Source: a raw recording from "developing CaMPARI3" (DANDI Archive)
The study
CaMPARI is a fluorescent calcium sensor that violet light converts permanently from green to red while calcium is high. Its fluorescence also dims reversibly when it binds calcium. To develop CaMPARI3, the authors expressed CaMPARI1 and candidate variants in mice with viral vectors and compared them by two-photon imaging of the living visual cortex.

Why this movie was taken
It is one of many recordings made for that comparison, here of CaMPARI1 delivered by local AAV injection in a P60 mouse. Primary visual cortex was imaged at 950 nm, 160 µm deep by the recording's name. Left: fluorescence; active neurons should get darker. Right: the same area, with dimming below each pixel's 85th percentile in this clip shown as white, in units of estimated noise. The clip has 150 frames over 39.73 s, about 0.27 s apart, each averaging 8 raw frames, with further smoothing in time and space, so fast events are blurred. It is an excerpt chosen using the authors' traces, not a random sample. Faint flickering mottle on the right is noise; tissue movement, bleaching, stray light or vessel shadows can also show, and no motion or bleaching was corrected. No spatial scale is recorded; whether stimuli were shown is not stated.

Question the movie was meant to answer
Does CaMPARI1 fluorescence change over time in this field and, if so, where, when and for how long?

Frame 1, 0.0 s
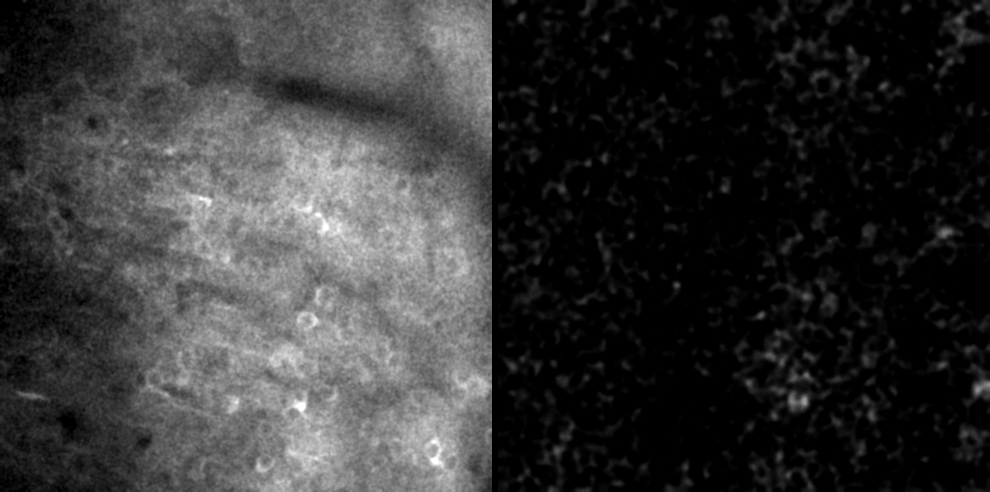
These are layer 2/3 neurons, judging by the 160 µm depth, in the visual cortex of a living mouse, carrying CaMPARI1 from a local viral injection. Many somata appear as rings because the sensor fills the cytoplasm and is sparser in the nucleus. Between them lies a glowing neuropil of dendrites and axons, with a few processes running in plane. Unlabelled blood vessels leave a dark band across the upper tissue and smaller dark spots elsewhere; uneven expression or optical access probably explains the dimmer flank. The true orientation is not given, so "lateral" here means away from that flank and "medial" toward it.

When a neuron fires, voltage-gated channels admit calcium, which binds calmodulin in the sensor and reversibly dims its green form. Buffering and pumps then lower calcium and fluorescence recovers. Permanent photoconversion also needs violet light, so this recording tests the reversible readout.

At the outset most of the field sits near its own bright reference level, with only noise-like mottle. The clearest exception is a soma-sized patch at one of the brightest labelled cells in the lower tissue, and another at a bright cell on the lateral edge of the field. These cells may already hold raised calcium, but a single frame cannot exclude slight tissue displacement, which shows most strongly at bright edges.

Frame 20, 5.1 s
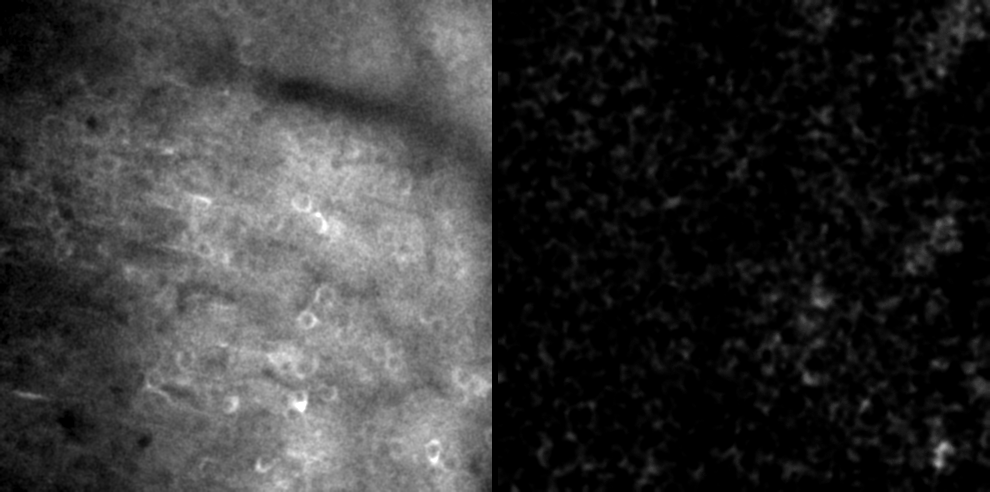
One structure beside the corner soma probably gains calcium here, while the tissue itself holds still. From about 2.5 s a bright limb along the lateral side of this ring-shaped cell, near the lower lateral corner, starts to dim; by 4.5 s it has lost about 14% of its fluorescence, whereas most of the bright ring it adjoins changes by less than 5%. A process or an overlying neighbour with its own calcium rise would do this. A small local shift remains possible, but the whole field moves sideways by no more than about a hundredth of a soma's width, and rings elsewhere, including the upper of the paired bright cells above mid-field, keep their contrast.

The dimming at the very bright cell in the lower tissue fades within about 1.6 s, as expected if calcium were cleared and the sensor released it. The lateral-edge patch, a mid-field ring soma and the lateral neuropil simply sit about 4–7% low throughout, with no clear onset, so they are not separable from a different starting brightness.

The field brightens by about 2% up to 3.2 s and then loses as much by 4.8 s, too evenly to pick out a population of responding cells.

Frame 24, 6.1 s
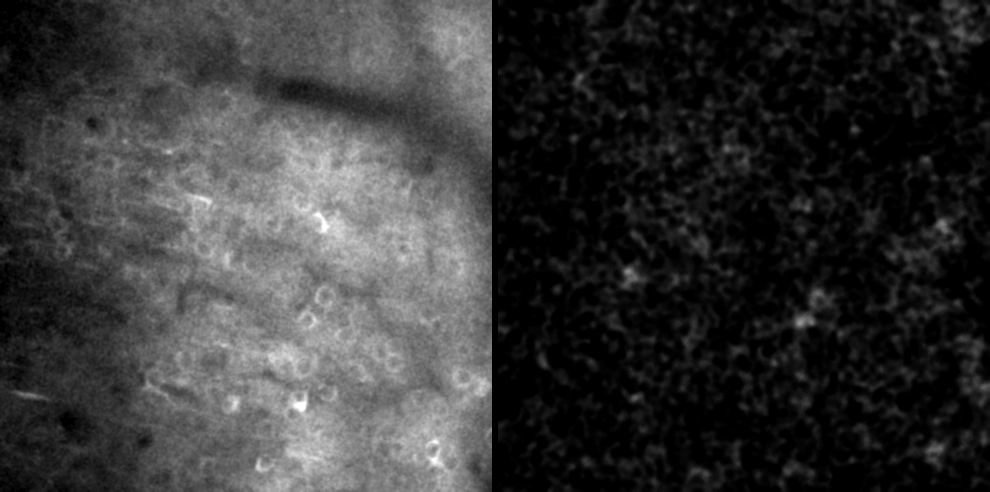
Several neurons begin to dim within about a second, as a bout of firing shared by part of the population would produce. Of two neighbouring mid-field ring somata, the lower falls to about 6% below reference between 5 and 5.9 s, while the upper stays about 5% low, as it has been from the start. The upper member of the bright pair above mid-field loses about 5% from 5.6 s, and its ring loses a quarter of its contrast while its touching partner is unchanged. Dimming confined to one of two adjoining cells fits calcium binding cytoplasmic sensor better than a moved plane.

A soma-sized patch in the dimmer flank strengthens from about 5.3 s and reaches roughly 8%. A bright, poorly outlined labelled clump lies there and fades with it, so this is probably a soma or dense process just out of focus.

The limb beside the corner soma recovers more than half of its loss. The whole field loses about 1% more over the same second. That shared drop is too small to explain the local losses, although a population calcium signal or a fall in brightness could cause it.

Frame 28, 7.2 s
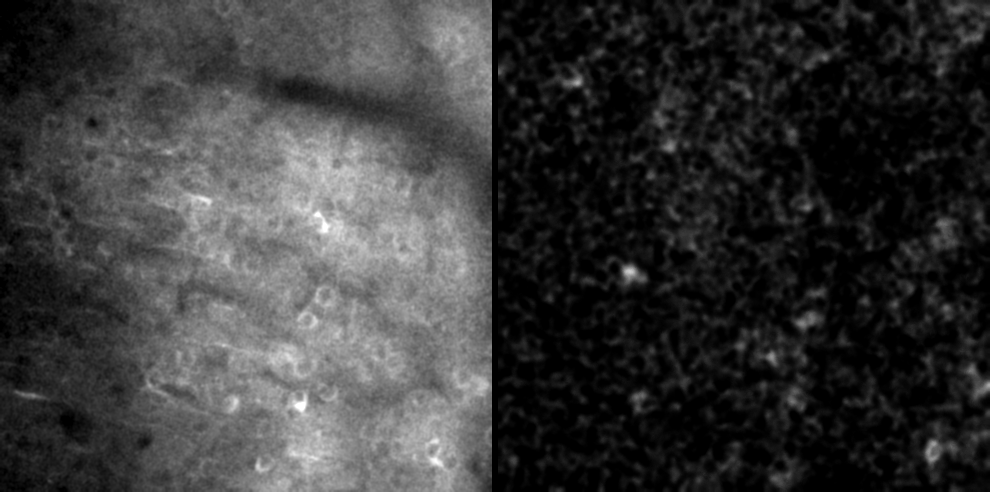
The corner soma itself now dims, probably as calcium rises in its cytoplasm. From about 6.7 s the loss closes into a ring matching the labelled ring, 5–7% deep over its upper and medial parts. This differs from the earlier loss, which followed only the limb on its lateral side, so two neighbouring structures probably take turns. A ring slipping out of focus could look alike, but other rings and the thin neurites in the lower tissue keep their contrast, so no general depth change is evident.

The flank patch deepens steadily to about 11%, one of the strongest dimmings so far, as its labelled clump fades. A slow calcium rise there is likely, though its blurred outline leaves the cell type open. The upper member of the bright pair and the lower mid-field soma hold losses of about 5–6%, while the upper mid-field soma drifts back toward reference. Weaker losses grow at a large pale cell body below the flank patch and at a small site above the bright pair.

The whole field is now at its dimmest so far, almost 3% below reference. Several cells dim with it but by two to four times as much, so shared brightness alone cannot account for them.

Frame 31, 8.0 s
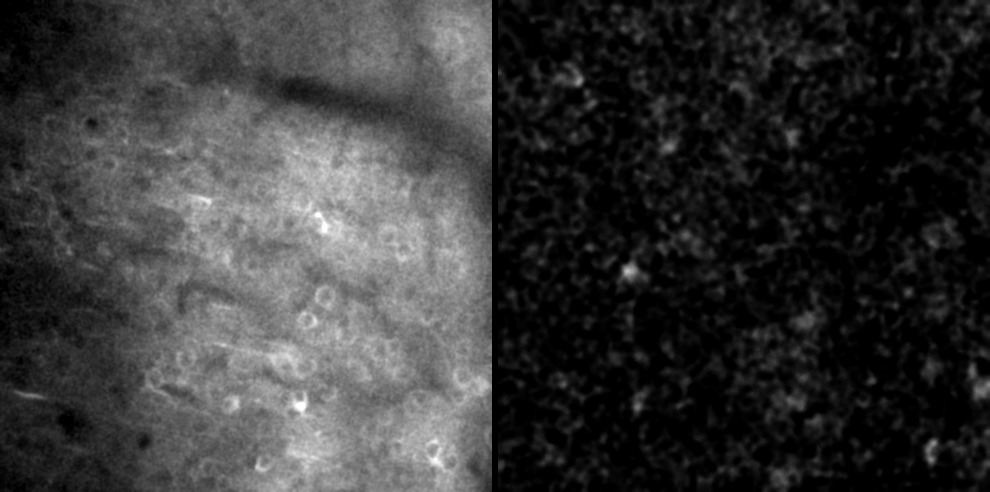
The active-looking neurons mostly hold or begin to recover, with no clear new soma joining them. The corner soma's ring of loss shrinks by 8.0 s to an arc on its medial side. Calcium clearance would release the cytoplasmic sensor gradually, and uneven recovery could follow from uneven sensor or noise around the ring. The lower mid-field soma and the upper member of the bright pair each regain only about 1%, so their calcium may be falling slowly. The flank patch stops deepening at about 11–12%, while the large pale cell body below it is still losing fluorescence.

The imaged plane shows no sign of shifting: the fine neurites in the lower tissue and the rings near the lateral edge keep their contrast within noise. The lateral-edge patch nevertheless stays several percent low, as it has since the start, so it behaves more like an offset in brightness than an event with an onset. Around the cluster below the mid-field pair, a small focus gives way to faint, diffuse dimming, too close to noise to call neuropil activity.

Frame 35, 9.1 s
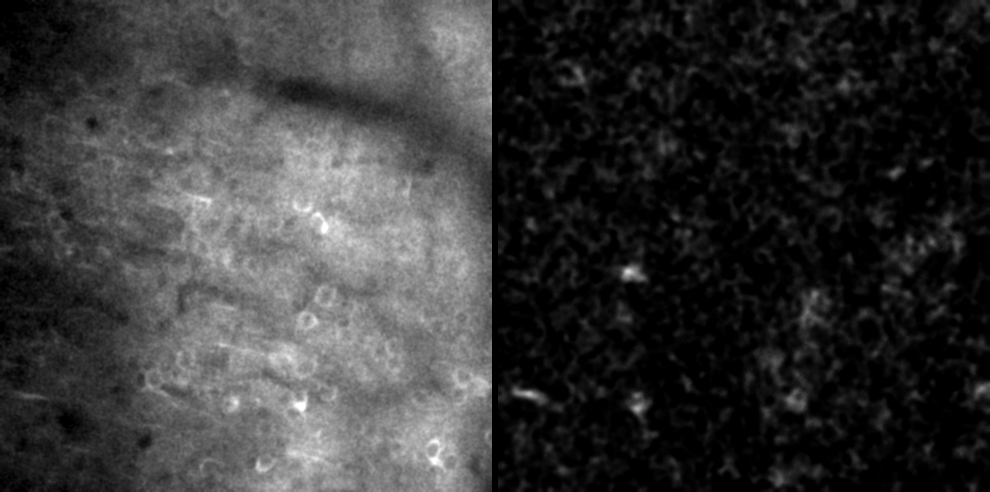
One bright neurite in the lower part of the dim flank now dims abruptly, the event of this second. From about 8.5 s it fades along its whole visible length and by 9.1 s has lost about 10% of its fluorescence and a quarter of its contrast. An electrically active dendrite or axon would fill with calcium along its length together; the process leaving the plane is possible, but neighbouring labelled structures do not shift with it.

Two cells finish or nearly finish recovering. The corner soma's ring of loss is gone by about 8.8 s, ending a spell of roughly two seconds. The upper member of the bright pair regains its ring by 9.1 s, about 3.5 s after it began to dim: a quick fall and slower return that fits calcium entry followed by clearance.

The lower mid-field soma is still about 5% low, and the upper shows a weak arc of loss near noise. The flank patch stays near its deepest, and the pale cell body below it reaches 8%. A pair of lateral rings loses a fifth of its contrast, with faint dimming around it, too briefly to assign. The very bright lower cell begins to dim slightly.

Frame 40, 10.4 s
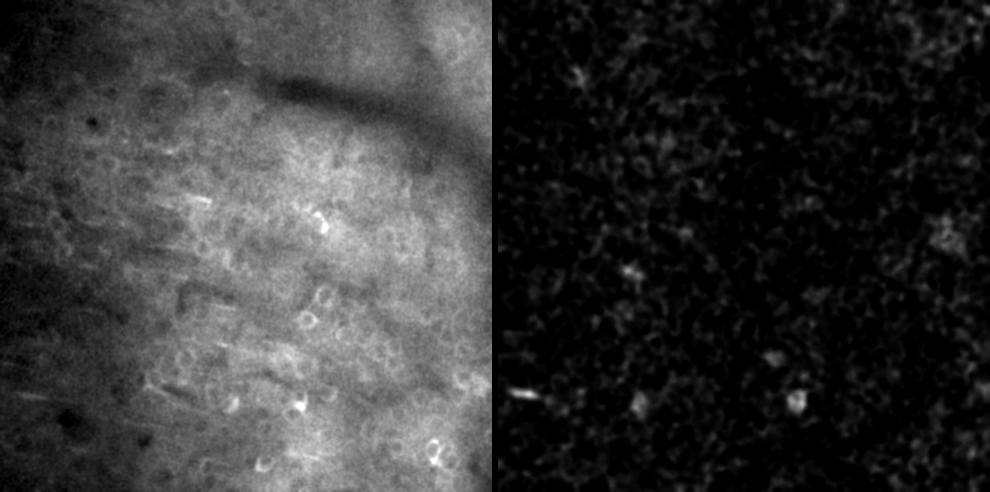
The very bright lower neuron is a candidate for a new calcium rise. Its dimming, only hinted at by 9.1 s, deepens over about 0.8 s, fills a soma-sized patch and then holds to 10.4 s. The loss is only about 4.5%, but the cell is bright enough for this to stand out from noise, and it was also dim at the start. Sustained firing would keep calcium-bound sensor dim like this; its saturated core hides any change of outline there.

The flank neurite reaches its lowest point at about 9.6 s, roughly 14% down, and begins to recover, so its loss was not a momentary flicker. The pale cell body in the dim flank is lowest at the same time, near 9%, while the flank patch above it fades gradually, as expected with calcium clearance. The lower mid-field soma recovers about half of its remaining loss. In the lateral neuropil, diffuse dimming gathers into a soma-sized patch without a clear ring.

The upper member of the bright pair dims again by about 4%, its ring weakening while its partner is unchanged. This is close to the noise floor, but a second short calcium rise would do it.

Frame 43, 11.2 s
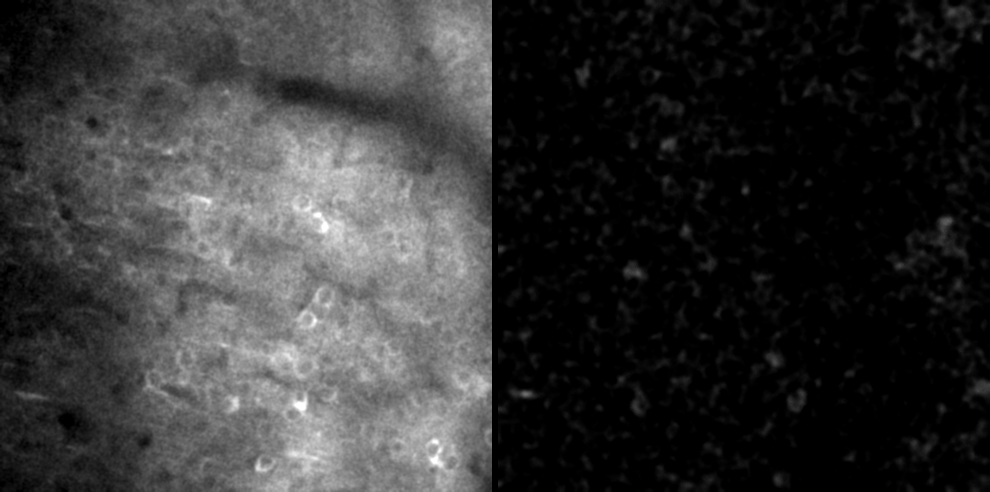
Most of the dimmed structures recover together, so their calcium is probably falling over the same second. The very bright lower neuron regains half of its loss from 10.4 to 11.2 s, the flank neurite and the pale cell body below the flank patch somewhat less, and the flank patch more slowly. The whole field brightens too, but only by about 1%; these structures recover relative to the tissue around them, by up to 4–5%, so returning brightness cannot explain them. They began to dim at different times over three seconds, which makes the near-common end notable. A shared end to firing would give it; a small depth change cannot be ruled out, yet rings elsewhere show no coherent change in contrast.

The bright neuron's remaining loss shrinks to a weak ring, as cytoplasmic sensor releasing calcium would leave. The upper member of the bright pair eases as well, its ring strengthening again.

The lateral tissue is an exception: its soma-sized patch breaks into diffuse dimming, and edge dimming persists weakly, in keeping with tissue that has sat low since the start.

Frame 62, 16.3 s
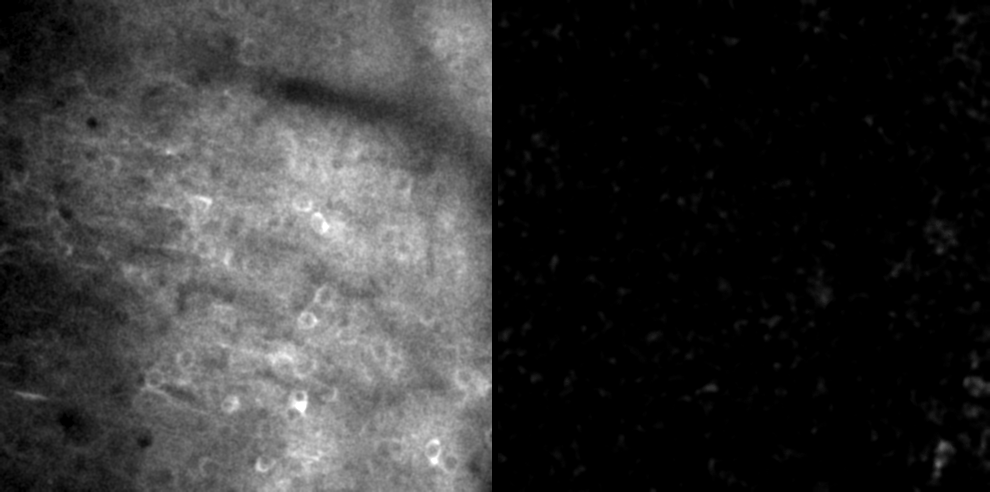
The limb beside the corner soma dims again, in its strongest loss so far, probably from a second calcium rise in that same structure. The field is quiet at 12.0–12.8 s, with the bright lower neuron back at reference and the flank neurite nearly so. The limb then falls within about a second to roughly 14% below reference by 13.3–13.9 s, holds through 15.5 s and is only partly recovered by 16.3 s. A fast fall and slow return is what burst firing followed by clearance and slow sensor unbinding would give. The loss has nearly the same outline as at 4.5–5.1 s, running along the lateral and lower margin, while most of the bright ring beside it loses less than 5%. An adjoining process or partly hidden soma is therefore likelier than the corner soma itself. The shape also suits a moving edge, but the surrounding tissue shows no measurable shift.

The pale cell body in the dim flank has a second, shorter spell, about 7% deep at 14.4 s and over by about 15.5 s.

Somata near the lateral edge look dimmest at 14.7 s, amid a faint, broad lateral dimming; local neuropil activity or a slight brightness drop could cause that. The limb outlasts it, so brightness alone cannot explain the limb.

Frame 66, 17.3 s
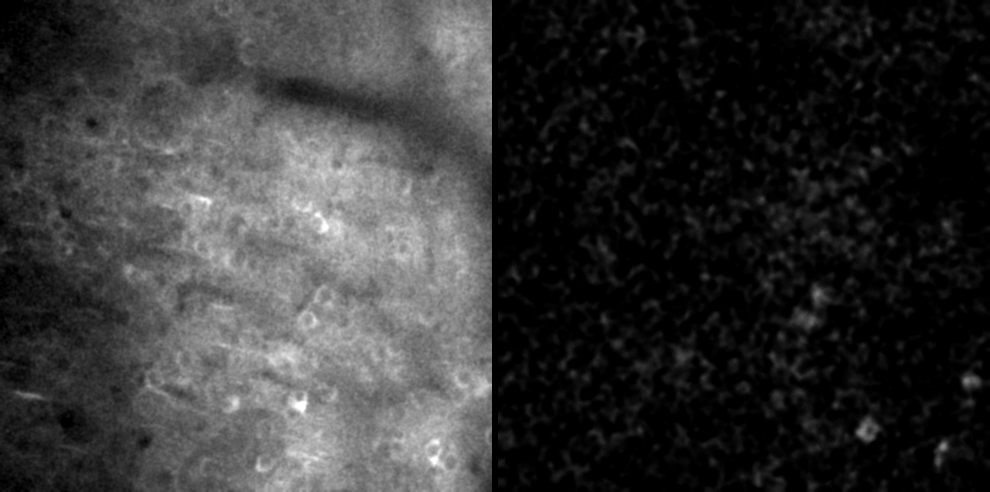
The lower mid-field neuron begins to dim, probably as calcium enters, while the whole field also loses some brightness. It is about 2% below reference at 16.3 s and 5–6% by 17.3 s, already more than the field's 1.5% drop, and its ring stays visible, as calcium-bound cytoplasmic sensor would allow. The upper mid-field soma stands out on the dimming map from 16.8 s, but it has sat 3–5% low for most of the recording and falls only about 1% further, so a calcium rise in it, or a fixed order between the two, is not established.

On the medial side of the corner soma, another cell dims as a ring from 16.8 s to about 4%. The shape suggests a calcium rise in cytoplasm around a dark nucleus, but no crisp labelled ring lies there. The limb beside the corner soma remains about 6% low.

Diffuse dimming spreads from 16.8 s even into sparsely labelled tissue. Neuropil activity could contribute, but a fall in brightness is simpler because the loss follows no labelling pattern. The bright pair's upper ring and the fine neurites in the lower tissue keep their contrast, so no depth change is apparent.

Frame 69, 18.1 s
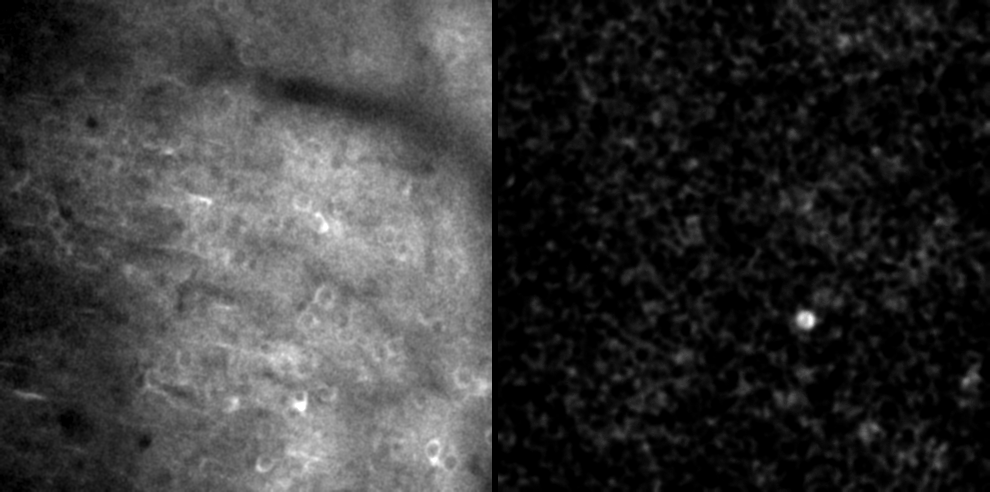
The lower mid-field neuron now gives the strongest evidence yet for a calcium rise in a single cell. Its dimming deepens steeply from 17.3 to 17.9 s, reaching about 12% by 18.1 s in a compact, soma-sized patch with a weaker centre. Its labelled ring fades but stays in place, while the touching upper neuron keeps its ring and regains a little fluorescence. A shared depth shift or brightness drop should not so readily separate two neighbours, so a burst of firing that admits calcium and dims cytoplasmic sensor is the likelier cause. A small local displacement remains possible.

The upper member of the bright pair also starts to dim, by about 3.5% at 18.1 s, roughly half a second after the mid-field cell; its partner is unchanged. This is weak, but it may be another neuron joining the same bout.

The ring-shaped dimming medial to the corner soma loses its outline yet stays about 4% deep, and the limb beside the corner soma keeps recovering slowly. Faint mottle now reaches tissue beyond the large vessel, favouring a slight field-wide brightness drop over local neuropil activity.

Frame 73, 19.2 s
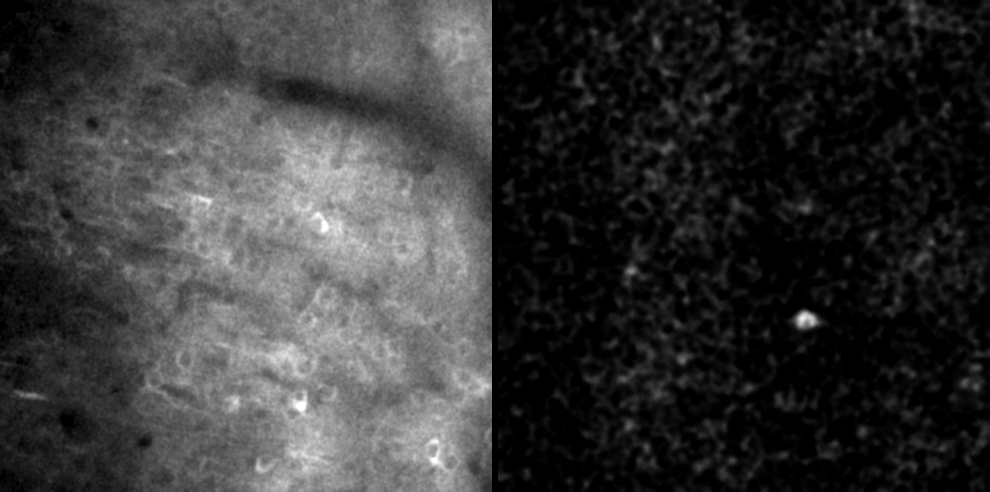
The lower mid-field neuron holds its dimming, strengthening the case that its calcium is high. The loss stays near 12% and soma-sized from 18.1 to 19.2 s, about two seconds after onset, while faint dimming largely clears from the tissue around it. A shared brightness drop therefore cannot explain it. Repeated firing could keep calcium entry ahead of extrusion, although slow unbinding could prolong the signal too; CaMPARI1 releases calcium several times more slowly than its successor CaMPARI2 (PMC6202339).

The upper member of the bright pair settles at a weaker loss of about 4.5%, its ring fainter while the partner beside it is unchanged. A modest calcium rise in that cell fits better than a change of focus. The flank patch also dims again, from about 3% to almost 7%, at the same labelled clump as before.

The touching upper mid-field cell stays in place and near its usual level. The mid-field patch becomes less round and slightly pointed on its lateral side; a proximal dendrite is possible but unresolved. Weak comb-like stripes at the very bright lower cell come with no measurable change in its brightness. The ring medial to the corner soma has almost cleared, and the limb beside that soma continues to recover.

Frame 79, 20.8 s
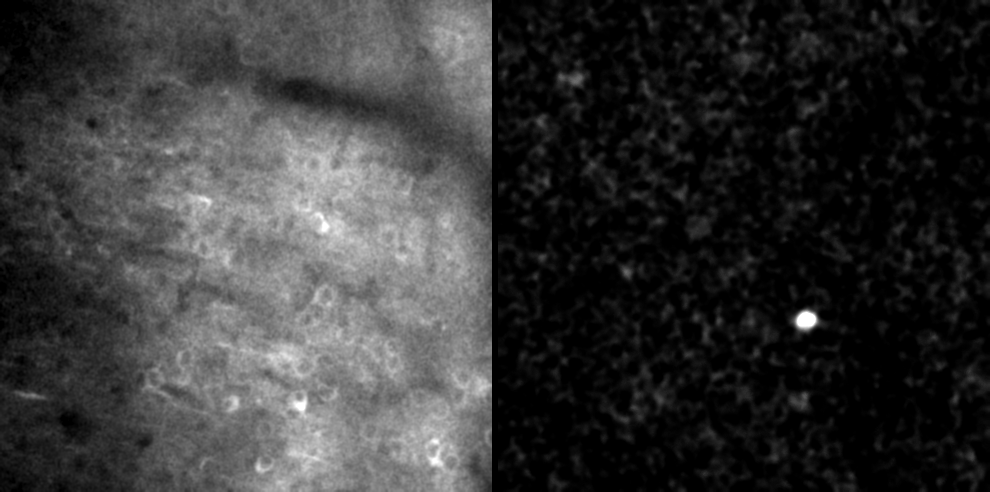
The lower mid-field neuron probably admits more calcium in a second step, because its dimming deepens sharply from about 12% at 19.2 s to 17% at 19.7 s and about 21% at 20.3 s, easing slightly by 20.8 s. Slow unbinding could prolong the earlier loss but not deepen it, so renewed or faster firing is likelier. The cell has now been dim for about 3.5 s. Its labelled ring almost vanishes into the neuropil, losing about two thirds of its contrast, while the touching upper neuron keeps its ring close to its usual level. The patch loses its weaker centre, but display saturation, smoothing and cytoplasm above or below the nucleus could fill it without nuclear calcium.

This cell leaving the plane is not fully excluded, but the tissue around it does not shift and its neighbour is unaffected, so calcium is favoured.

Two weaker losses continue: the flank patch stays about 6% low, and the upper member of the bright pair eases from 4.5% to 3%. A weak patch returns at the very bright lower cell, and faint dimming appears in the sparsely labelled upper flank; neither resembles the mid-field response. The neuropil shows no matching drop.

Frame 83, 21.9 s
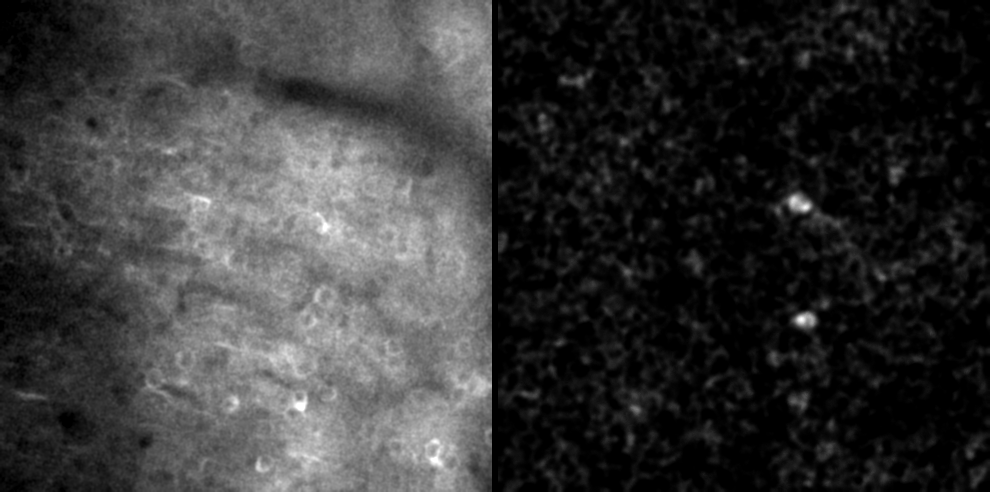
The lower mid-field neuron is probably clearing calcium, because its dimming eases steadily to about 10% by 21.9 s and its labelled ring re-emerges. The loss now has a weaker centre again, as expected if calcium-bound sensor lies mainly in the cytoplasm. Extrusion and buffering now seem to outpace entry, though about 4.5 s after onset the cell is not back at reference.

A second neuron probably fires now: the upper member of the bright pair. Its loss, already a few percent since about 18 s, deepens from 21.3 s to almost 11% at 21.9 s and fills the whole soma while its ring sinks toward the neuropil. Its partner, less than a soma's width away, keeps its contrast, so a cell-specific calcium rise is likelier than a moved plane. Like the mid-field cell, it takes a weak first step and then a stronger one. A faint line of loss extends from it obliquely toward the lateral tissue; a dendrite gaining calcium with its soma could produce this, but the line is barely above noise.

The flank neurite also dims slightly, by about 5%.

